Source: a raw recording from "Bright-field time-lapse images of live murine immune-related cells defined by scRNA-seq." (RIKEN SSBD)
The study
Single live mouse cells were filmed in bright field, then isolated with an automated cell picker and profiled by single-cell RNA sequencing, which gave each cell its type. One set covers three cell lines (T cell, leukemia, hematopoietic progenitor), the other primary blood CD4+ T, CD8+ T and B cells.

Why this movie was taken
It is one of many recordings pairing a cell's appearance over time with its sequenced type; it was not chosen for any event. This cell was typed as the leukemia line; the lines were imaged as a mixture (inferred from the file name). Nikon Ti2-E inverted microscope, 20x objective, one focal plane, 30 frames 1 min apart, 0 to 29 min. There is no fluorescent marker: grey levels are optical contrast and depend on focus. The field is a 32 x 32 µm crop, enlarged 4x to 0.08 µm per pixel, with one fixed contrast and no frames dropped or averaged. The crop appears re-centred on the cell in each frame (inferred), so travel across the dish cannot be read. No treatment or stimulus is recorded; medium, temperature and substrate are unknown.

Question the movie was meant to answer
What do the shape, outline and internal texture of this cell look like over 29 min, and do they change?

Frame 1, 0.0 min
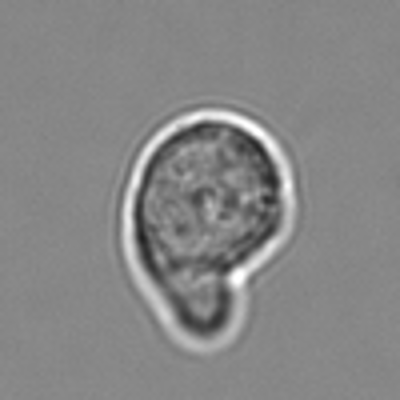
This is a single mouse leukemia-line cell, a blood-lineage cell that is probably growing in suspension. Leukemic blasts of this kind typically have a large nucleus, prominent nucleoli and a thin rim of cytoplasm. Beneath the membrane lies an actin-myosin cortex whose tension tends to round the cell. Where the cortex weakens or detaches, internal pressure pushes out a bleb; where actin polymerises, it drives a protrusion; and where myosin contracts at the rear of a polarised leukocyte, it gathers a uropod. With no stimulus recorded, the movie probes which shapes the cell makes spontaneously, to be paired with its transcriptome.

At the start the cell is already asymmetric. A rounded body about 12 µm across carries one blunt lobe some 5 µm long, set off by a sharp notch on one side but merging smoothly with the body on the other. The body's broad, mottled interior is probably mostly nucleus, its darker patches perhaps nucleoli or chromatin clumps, and a dark arc at the base of the lobe may be the nuclear edge. The lobe is more uniform inside, as expected if it holds mainly cytoplasm. The unbroken outline suggests an intact, probably living cell. One frame cannot distinguish bleb, leading protrusion or uropod; how fast the lobe changes will help.

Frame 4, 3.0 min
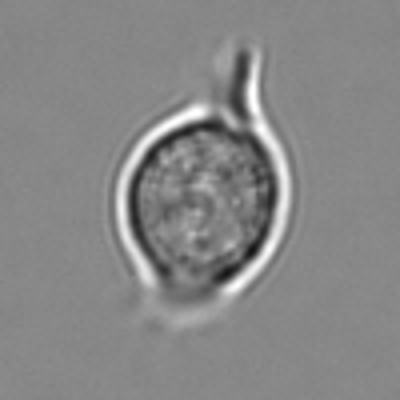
The cell is remodelling its surface within a minute or so while the body stays rounded, which suggests local, probably actin-driven protrusion rather than a stable polarity. By 1 min the blunt lobe has given way to a faint, ill-defined extension. At 2 min the same pole carries a broad, irregular veil beside an almost circular body, with a small fuzzy projection on the flank. By 3 min the veil has shrunk to a blunt cap, and a new process about 5 to 6 µm long and 1 to 2 µm wide stands near the opposite pole.

The irregular veil fits a ruffle or lamella better than a smooth, spherical bleb, and such rapid turnover argues against a settled uropod. The narrow process could be a finger or a sheet seen edge-on. From 1 to 3 min the interior mottling stays recognisable and rocks about 20° one way and back, with the veil moving alongside it, so the loosely held cell does turn a little. So small a turn cannot carry a process to the opposite pole, which makes new protrusion there more likely than rolling. Parts of these extensions probably also lie outside the focal plane.

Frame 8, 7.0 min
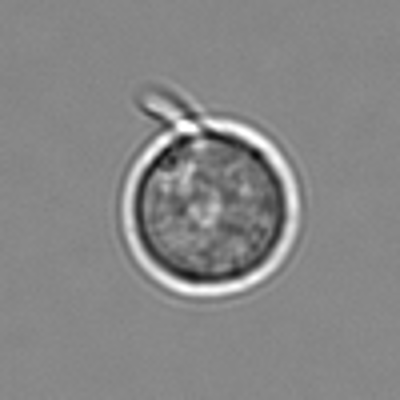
The cell swings from stretched to round within about two minutes, so its cortex is probably alternating between local protrusion and whole-cell contraction. At 4 min the narrow process has given way to a broad-based, tapering tip and the opposite cap has gone, leaving the body lemon-shaped. By 5 min the tip is a smooth cone above a faint arc, perhaps the nuclear edge. From 3 to 5 min the interior mottling keeps its pattern and orientation, so the cell reshapes here rather than rolls. At 6 min the cone is gone, and by 7 min the body is a near-perfect circle about 12 µm across, as expected if myosin tension pulls the surface in.

Within that last minute a new flap, about 5 µm long and 2 µm wide, appears on the same side. Its narrow base fits a thin ruffle or finger better than a broad bleb.

The body's width hardly changes as its length falls, so the cell has either thickened vertically or rolled between 5 and 6 min, when the mottling does become unrecognisable, pointing its cone out of the plane. The body itself now deforms, and not only its thin margins.

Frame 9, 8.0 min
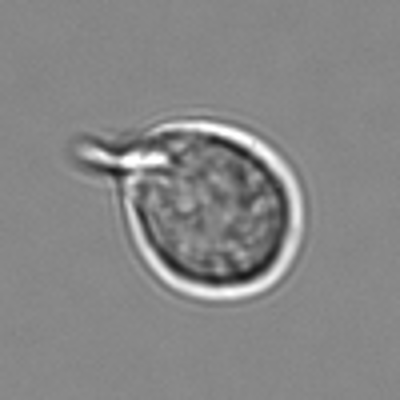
The cell is leaving its rounded state after a minute at most, with the surface around the process now drawn out into a broad shoulder that makes the body a blunt teardrop. The far side stays smoothly curved, so the change is local; probably actin is pushing out, or the cortex yielding, around the process base. The weaker edge contrast there fits a thinner, sloping margin.

The process, if it is the same one, has lasted a minute but changed form. It still projects about 4 µm and is under 2 µm wide, slightly bent, but its root now runs some 3 µm inside the body's outline. This suggests a fold or ridge arising from the upper or lower surface, favouring a ruffle seen edge-on over a simple finger at the rim, though a finger crossing the body would look similar.

Its attachment has also shifted around the body while the interior mottling has rearranged, so rolling remains a plausible contributor. Whether this is becoming a lasting front or rear is not yet clear.

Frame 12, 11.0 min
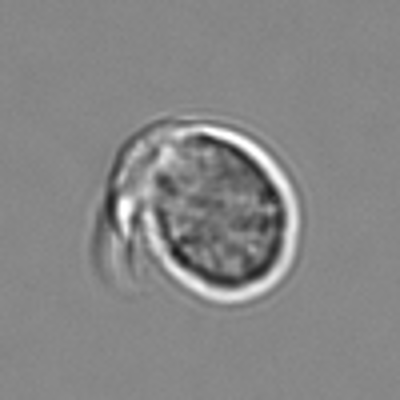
The cell keeps one side protrusive while remaking its membrane there every minute, which fits a ruffling, actin-driven front. By 9 min the narrow process has given way to a low, broad cap with faint wisps beyond it. At 10 min a thin, ragged veil reaches some 4 to 5 µm out while the opposite end becomes slightly pointed, and by 11 min a crescent about 3 to 4 µm wide hugs the body, trailing fine streaks that look like folded sheets or ribs.

The rest of the outline stays smooth, so activity is confined to one sector. Within it the active site wanders, and by 11 min it sits roughly 50° further round the margin than at 7 min. The protrusions are short-lived while activity on this side has lasted at least four minutes, which softens my early doubt about polarity. The interior mottling cannot be followed from frame to frame here, so the shift could be the site moving or the cell turning.

Beneath this pole, a curved fold at 9 min is followed by a ring about 2 µm wide at 10 min, no longer distinct at 11 min. A ruffle closing into a macropinosome could do this, but so could a vacuole or surface fold passing through focus.

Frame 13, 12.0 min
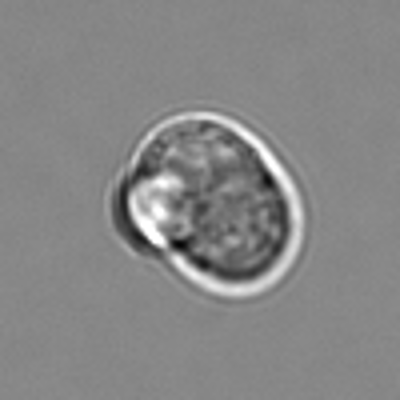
The cell has withdrawn or folded back most of its thin veil within a minute, and the body now appears to bulge into the space behind it. The trailing streaks are gone and only a smooth crescent about 7 µm long and 1 to 2 µm wide remains. Beside it, the thin, pale shoulder of 11 min now has a crisp rim and a mottled interior continuous with the body, as expected if cytoplasm flowed in and thickened it. Actin probably pushed the sheet out first, with cortical tension then driving contents after it, though a change in tilt could look similar.

A shallow notch marks one end of the crescent. Just inside it lies a strongly refracting patch about 4 µm across, with bright spots. It could be the ruffle folded onto the cell's surface, a protrusion pointing along the viewing axis, or fresh vacuoles; no closed ring establishes macropinocytosis.

The active site has moved another 20° or so in the same sense, to about 75° from its place at 7 min. A short-lived polarity is still plausible, but its site is travelling around the margin or being carried by a turning cell.

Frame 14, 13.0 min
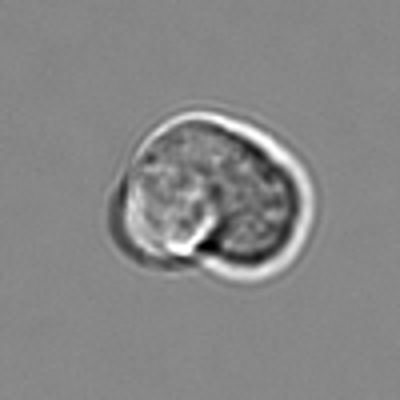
The cell has deepened the shallow notch beside its protrusive pole into a cleft reaching some 3 to 4 µm inward, so the body now looks bean-shaped, with two broad lobes. The part in front of this fold has grown from the 4 µm patch of 12 min to a lobe some 7 µm deep, as if contents were flowing into it. A local band of actomyosin may be tightening at the fold, or the two lobes may be bulging around a stretch of cortex that stays put. The opposite flank is only slightly flattened, so this is a one-sided fold and gives no good evidence of a division furrow. The paired bright and dark edges of the cleft suggest a steep step in thickness, which one lobe overlapping the other would also produce.

The protrusive lobe still carries its thin crescent, now extended to about 9 µm along the margin, while the other lobe keeps a smooth, thick-edged outline. The crescent now sits about 110° around the margin from the site of 7 min, so any front here is a travelling one, or the cell has turned. The strongly refracting patch has given way to ordinary mottling, with the brightest band now at the cleft itself. This favours a fold in the surface over lasting vacuoles, though a focus change could also hide them.

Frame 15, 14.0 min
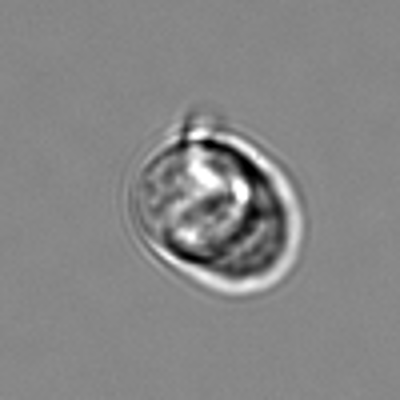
The cell has closed the mouth of its cleft and drawn in its crescent within a minute, pulling itself into a smaller, smooth-edged oval about 14 by 11 µm, but the fold itself has moved rather than gone. Whole-cell cortical contraction could shrink the outline, but the cell would then have to thicken vertically, because volume is unlikely to fall so fast. Rolling, or one lobe sliding over the other, would also do it.

A curved bright-and-dark step now crosses the cell's face, enclosing a rounded region 8 to 9 µm wide. It resembles the step that marked the cleft, but the end beyond it has shrunk from about 6 to under 4 µm. The formerly protrusive lobe is therefore growing at the expense of the other end, either because contents pass through the fold or because the lobe overlaps the rest. The strongly refracting patches nearby fit steep folds better than a sudden change in the nucleus or new vacuoles.

A short, faint process, 2 to 3 µm long, now projects about a third of a turn from the lost crescent, and a refracting band runs inward from its base, as in the ridge at 8 min. Either the protrusive site moved or the cell turned; my short-lived front no longer holds its place in the outline.

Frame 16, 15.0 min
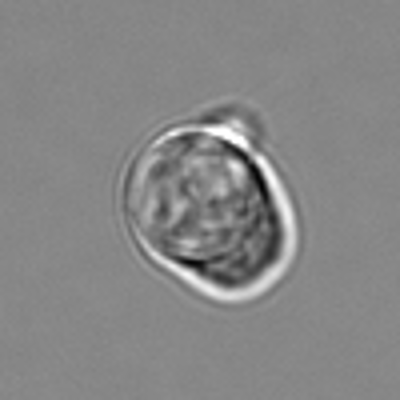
The fold across the cell has softened and moved on toward the narrow end within a minute, while the small process has spread into a broader flap, so the cell is still remodelling its surface rather than staying contracted. The strong bright patches have given way to fine mottling. A faint arc, beginning at a dark nick on one flank, still separates a large rounded part from an end now only 2 to 3 µm deep. It is probably the remnant of the step, which has stood closer to that end in each frame since 12 min, as expected if one lobe is filling while the other empties. A turn of the cell or a change in focus could contribute.

The short process is now a low, faint cap about 5 µm wide and 2 µm high, shifted some 30° along the margin. Actin probably widened it into a thin ruffle, but a sheet turning from edge-on to face-on would look much the same.

The body has become a blunt teardrop, tapering at the end roughly opposite the flap. The rounded part, perhaps mostly nucleus, and the small tapered end could be an early front and rear, but given how quickly earlier shapes vanished, one frame does not establish polarity.

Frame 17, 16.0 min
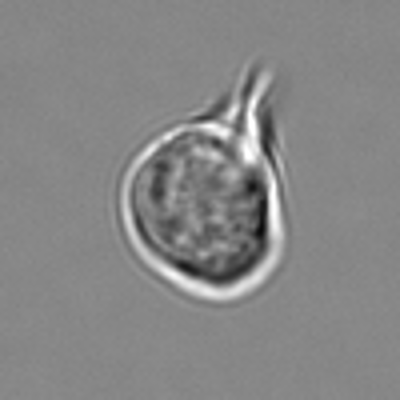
The cell has turned its low flap into a long process within a minute, at nearly the same place on the margin. The process now reaches about 5 to 6 µm beyond the body and is roughly 2 µm wide. Its flared base, with thin webs on both flanks, fits a folded or edge-on ruffle better than a plain finger. Actin could have extended it by about 4 µm in this time, but the flap may simply have swung edge-on. If its tip were stuck to the dish, a body moving away would also stretch it, and the re-centred crop would hide that.

The strongly refracting root runs 1 to 2 µm inside the outline, as at 8 min, so the process probably arises partly from the upper or lower surface.

The opposite end has become broader and blunter, and the arc that set it apart has gone. This weakens my suggestion of an early front and rear: protrusion continues on one side, but no distinct rear has formed.

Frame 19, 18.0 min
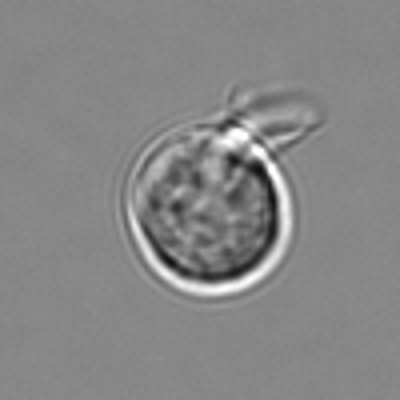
The cell withdraws most of its long process and raises a new sheet from nearly the same side within two minutes, while its body rounds up. By 17 min the long process has gone, leaving only a faint cap about 1 µm high along a smooth margin. By 18 min a thin, leaf-like flap reaches about 7 µm along its length and 3 to 4 µm across, leaning over the cell's shoulder from a narrower base.

Lengthwise streaks within the flap look like folds or ribs in a sheet, which fits an actin-driven ruffle better than a smooth bleb. The earlier process may therefore have been a similar sheet seen edge-on, and part of the cycle could be a flap swinging out of focus and back. No strand remained at 17 min, which weakens my idea of a tip stuck to the dish.

The strongly refracting root has returned inside the outline. Protrusion has now continued since 14 min, but its site has slid about 50° around the margin in that time, and the rounded opposite side still shows no distinct rear.

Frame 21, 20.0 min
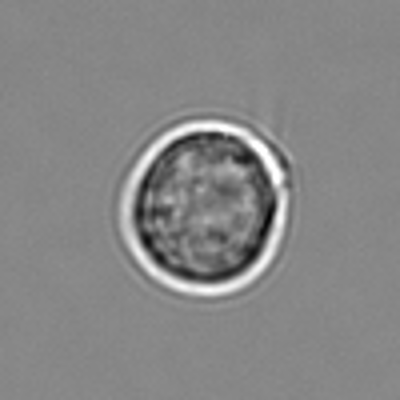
The cell has folded down or withdrawn its flap over two minutes and is again almost spherical, so cortical tension now seems to outweigh protrusion. At 19 min the leaf-like flap became a ragged, roughly triangular veil, with one edge running off the body at a tangent and a knobbly margin some 4 to 5 µm out. By 20 min only a cap about 4 µm long and less than 1 µm high remains. A ruffle whose free edge crumples as its actin disassembles would look like this, though a sheet flipping edge-on is also possible.

Faint streaks still extend a few micrometres beyond the cap, so part of the sheet may survive out of focus.

The body stays about 12 to 13 µm across, with an even rim as at 7 min, so the change is mostly confined to the protrusive site. That site has slid some 20 to 30° around the margin since 18 min, in the same sense as before, either by moving or because the cell turned slightly.

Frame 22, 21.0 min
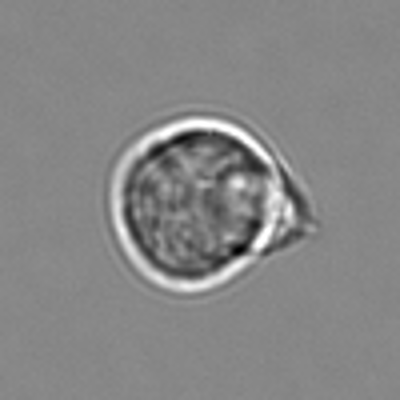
The cell has left its rounded state within a minute, raising a triangular web about 3 to 4 µm high on a base some 7 to 8 µm wide. Cortical tension's upper hand at 20 min was therefore brief. The body's rim can still be followed beneath the web, which fits a thin sheet laid against an almost spherical body better than a bleb filling with cytoplasm.

The web's nearly straight sides run tangentially off the body and meet at a small, refracting tip, as if membrane were stretched over a stiff actin rib or held by a tip stuck to the dish. The knobbly material inside suggests folds. Rapid regrowth is possible, but the faint streaks left at 20 min mean a surviving sheet may have swung back into focus.

The site now lies some 40° from the last cap, continuing the same sense of travel, so it has gone about 110° around the margin since 14 min. In other cells, protrusions can travel along the cell perimeter [PMC3914813], and a ruffle doing so would look like this; a slowly turning cell would too, because the mottling cannot be followed through these minutes. A bright spot about 1 µm across beneath the web could be a vesicle or a surface fold.

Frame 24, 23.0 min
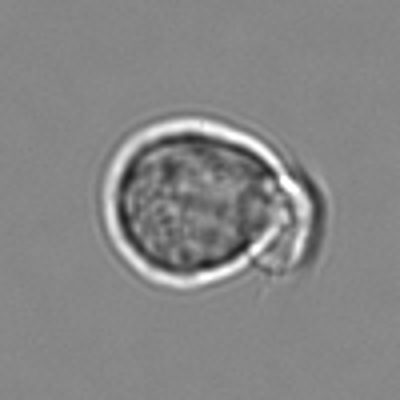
The cell is still remodelling one pole as a flexible sheet, and by 23 min its body is being drawn out toward that pole. At 22 min the triangular web has become a blade about 3 µm wide, reaching some 5 to 6 µm beyond the body and swept almost tangentially off it. A minute later the blade is shorter and has opened into a pocket. A thick outer fold about 7 µm long runs to one side, and a thin, knobbly-edged web bridges it to the body.

The broad, blunt end at 22 min weakens my idea of a stiff rib or single stuck tip; a ruffle that bends and curls as its actin turns over fits better. The pocket could be a macropinocytic cup, but no closed vesicle is visible.

The body's rim continues beneath the web, now tapering into a teardrop. Cytoplasm is probably pushing toward the sheet, although rolling could contribute. The bright spot seen at 21 min did not persist in place, which favours a surface fold or focus effect over a lasting vacuole.

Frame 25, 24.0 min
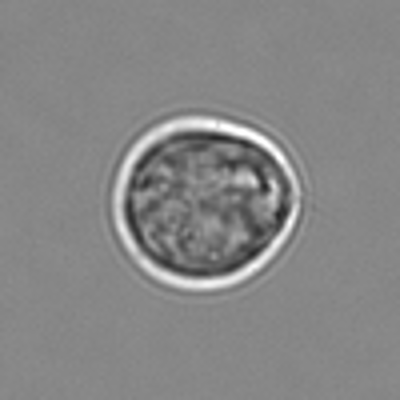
The cell has cleared its thin sheet from the outline within a minute, by pulling it in or folding it over its own surface. Both the thick outer fold and the knobbly web of 23 min are gone, and a continuous rim closes a body about 13 by 12 µm. The body has hardly shrunk, so this looks like local loss of the ruffle, perhaps as its actin disassembled, more than whole-cell contraction. The same pole keeps a blunt taper, so that site has not fully rounded up.

Just inside it, a strongly refracting patch 2 to 3 µm across has appeared, capped by a dark arc about 4 µm long. The pocket may have closed into a macropinosome, but the arc does not form a complete ring, and a sheet collapsed onto the upper or lower surface fits equally well. The similar patch at 12 min vanished in a minute, which favours a fold; persistence or inward movement would favour a vesicle. Rolling could also carry the sheet over the body, especially since the mottling has rearranged.

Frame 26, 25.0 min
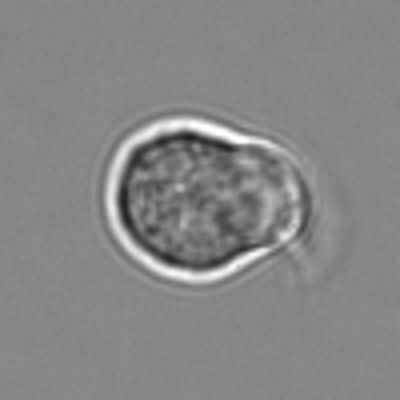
The cell is pushing its body out into the protrusive pole, turning the blunt taper of 24 min into a broad lobe about 5 µm long and 8 µm wide. The whole cell has lengthened from about 13 to 15 µm and narrowed slightly, as expected if cytoplasm is flowing into the lobe. A shallow waist on both flanks may mark local actomyosin tightening, or just the boundary where softer cortex bulges out. The lobe's thin edge and the other end's thick, smooth rim suggest that it is flatter than the body, which fits a spreading front better than a spherical bleb or division.

A pale arc inside the lobe could be the nuclear edge or a surface ridge. Faint streaks 2 to 3 µm beyond the lobe show thin membrane there again, either regrown or out of focus at 24 min. The refracting patch and dark arc have not persisted, which favours a collapsed fold over a macropinosome, though defocus or rolling could hide a vesicle.

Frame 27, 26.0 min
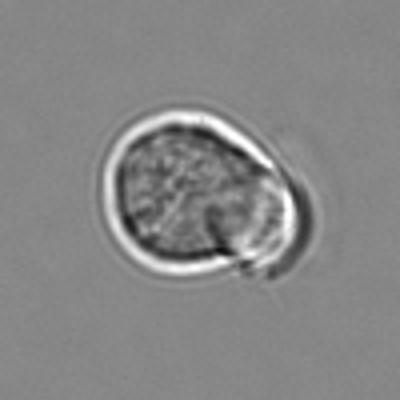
The cell keeps its lobe but swings round slightly, and the lobe's thin edge shows as a distinct sheet again. The body's mottling has turned about 16° in the same sense as the lobe, so much of the sideways skew is a small turn of the whole cell rather than a shift of the front across its surface. One flank's shallow waist has straightened into a smooth shoulder, while the other has sharpened into a notch with a dark arc running some 3 to 4 µm inward. This one-sided fold argues against the actomyosin band around both flanks that I suggested at 25 min. Cytoplasm bulging unevenly beside a stiffer stretch of cortex, or the lobe partly overlapping the body, fits better.

A smooth crescent about 8 to 9 µm long and 1 to 2 µm wide now wraps the lobe's outer margin. It is probably an actin-supported ruffle, regrown or brought into focus from the faint membrane seen a minute ago. The refracting streaks just inside it fit folded membrane.

The crescent beside a notch resembles the 12 to 13 min arrangement, so the cell may be returning to similar shapes. Activity remains at the same pole.

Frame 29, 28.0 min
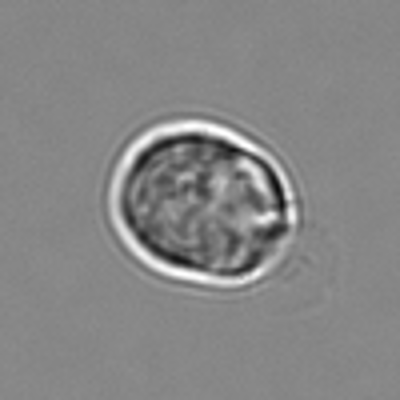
The cell expands its front lobe, then pulls it in within a minute. By 27 min the notch and dark arc are gone, which favours a transient fold or overlap. The lobe is now smooth, pale and some 7 µm long, and the coarse mottling stays in the body. Cytoplasm has probably flowed in while the bulky nucleus stayed behind. So clear a lobe keeps a large bleb in play, softening my preference at 25 min for a spreading front. Blebs in other cells inflate within tens of seconds [PMC9337749], though, and this lobe has stood for at least two minutes with a thin crescent along its edge, which suggests an actin sheet.

By 28 min the cell is a blunt oval about 14 by 12 µm. The body's mottling keeps its pattern and orientation over this minute, so the lobe was probably withdrawn, with cortical contraction driving the contents back, rather than hidden by the whole cell rolling; the lobe alone could still have folded over or under the body. Strongly refracting bands and a small dark cleft just inside the same pole resemble the patch at 24 min, so they are probably crumpled surface rather than vacuoles. Faint arcs some 4 µm outside suggest that some thin membrane remains out of focus.

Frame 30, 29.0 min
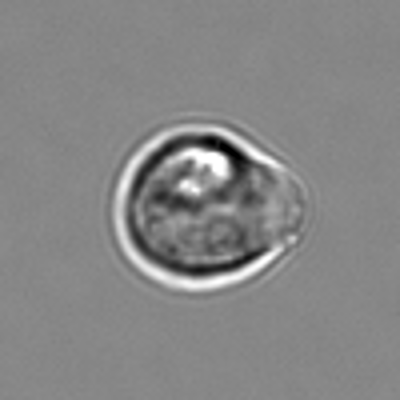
The cell ends the recording by pushing out the same pole again, so the contraction seen at 28 min lasted a minute at most. The blunt oval has become a teardrop, with straight flanks converging on a blunt cap about 6 µm wide. The cap's margin is faint while the rest of the rim stays thick, suggesting a thin, flattened front; this shifts the balance back from a large bleb toward an actin-driven sheet. The faint outer arcs are no longer visible, so that membrane has probably been withdrawn, drawn into the cap or moved further from focus.

The crumpled bands have left the pole, and a strongly refracting patch about 4 µm across now lies deeper over the body, beside one flank. Folded membrane may have been swept rearward, but rolling or a new fold could also place it there. A faint ring 2 to 3 µm wide nearby could be a nucleolus or a vesicle.

Since 21 min every sheet and lobe has come from this one pole, within about 25° either way, while the opposite end has stayed smooth and round. That is the cell's longest-held polarity in the movie, a front of at least eight minutes, although no tail or uropod has formed behind it. The cell shows no sign of division or death.

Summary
This leukemia-line cell keeps reshaping its surface, probably through actin pushing thin sheets outward while cortical actomyosin tension pulls the surface round. A lobe at 0 min gave way to veils and a narrow process by 3 min, and the body was nearly circular at 7 min. From 7 to 13 min, ruffle-like sheets formed and vanished while their site shifted about 110° around the margin, ending beside a deep one-sided cleft. From 12 to 15 min the fold at that cleft moved toward the far end, so that one lobe grew as the other shrank. At 14 min protrusion restarted about a third of a turn away, and it then slid back about 110° by 21 min, through a long process at 16 min, a leaf-like flap at 18 min and near-rounding at 20 min. From 21 min one pole stayed active: a web, a blade and a pocket by 23 min, a cleared outline at 24 min, then a lobe of the body itself at 25 to 27 min that drew in at 28 min and pushed out again at 29 min. Actin, myosin and attachment were not imaged. The cell turns by 15 to 25° at times, but the mottling shows no large turn at 2 to 5 min or 25 to 28 min; elsewhere rolling or defocus could contribute.

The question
The movie answers the question clearly for outline and only partly for texture and mechanism. The outline changes throughout: lobed at 0 min, oval with a crescent at 12 min, round with a long process at 16 min, a smooth, blunt-tapered oval at 24 min and a teardrop at 29 min. A rounded body about 12 to 13 µm across recurs, and most individual protrusions change within one or two minutes. Texture is usually mottled, and it changes too: the pattern can be recognised from one minute to the next mainly at 1 to 5 min and 25 to 28 min, and is otherwise lost within a minute. Strongly refracting patches come and go, most strikingly at 12, 14 and 29 min. In a round, still cell of the same type in this dataset the mottling persists for many minutes, so rapid loss is not inherent to this cell type or this kind of imaging; it accompanies the shape changes here. One focal plane still cannot separate organelle movement from surface folds, rolling or defocus. A single cell also cannot show which features identify the leukemia type: of three other leukemia-typed cells, one stayed round and two were elongated, with a tail or a knob at one end.

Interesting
1. Protrusions turn over in a minute or two while their site shifts more gradually: about 110° one way from 7 to 13 min, about 110° back from 14 to 21 min, then nearly fixed to 29 min. This could be a polarity signal that travels and then settles; protrusions that travel along the perimeter are known in other cells [PMC3914813]. Confidence is moderate for the shift and low for its cause, because a turning cell would look alike while the mottling cannot be followed. Imaging actin and a Rac or PI3K reporter in 3D, with a nuclear marker to track rotation, would test it.

2. Refracting patches often appear as sheets leave the outline (12, 14, 24 and 28 min), and a pocket precedes the one at 24 min. This could be folded membrane or macropinocytosis. I favour folds, with low to moderate confidence, because the patches do not persist in place. Fluorescent dextran plus a membrane dye would separate them.

3. The body twice seems to move its contents into a lobe: behind the sweeping fold at 12 to 15 min, and at 25 to 29 min, when one pole extends, retracts and extends again with coarse mottling left behind at 27 min. Pulses of contraction may drive cytoplasm past a bulky nucleus. Confidence is low to moderate, because one lobe sliding over the other could mimic the first case. Myosin and nuclear imaging in 3D, with and without blebbistatin or an Arp2/3 inhibitor, would test it and help separate bleb from actin sheet.

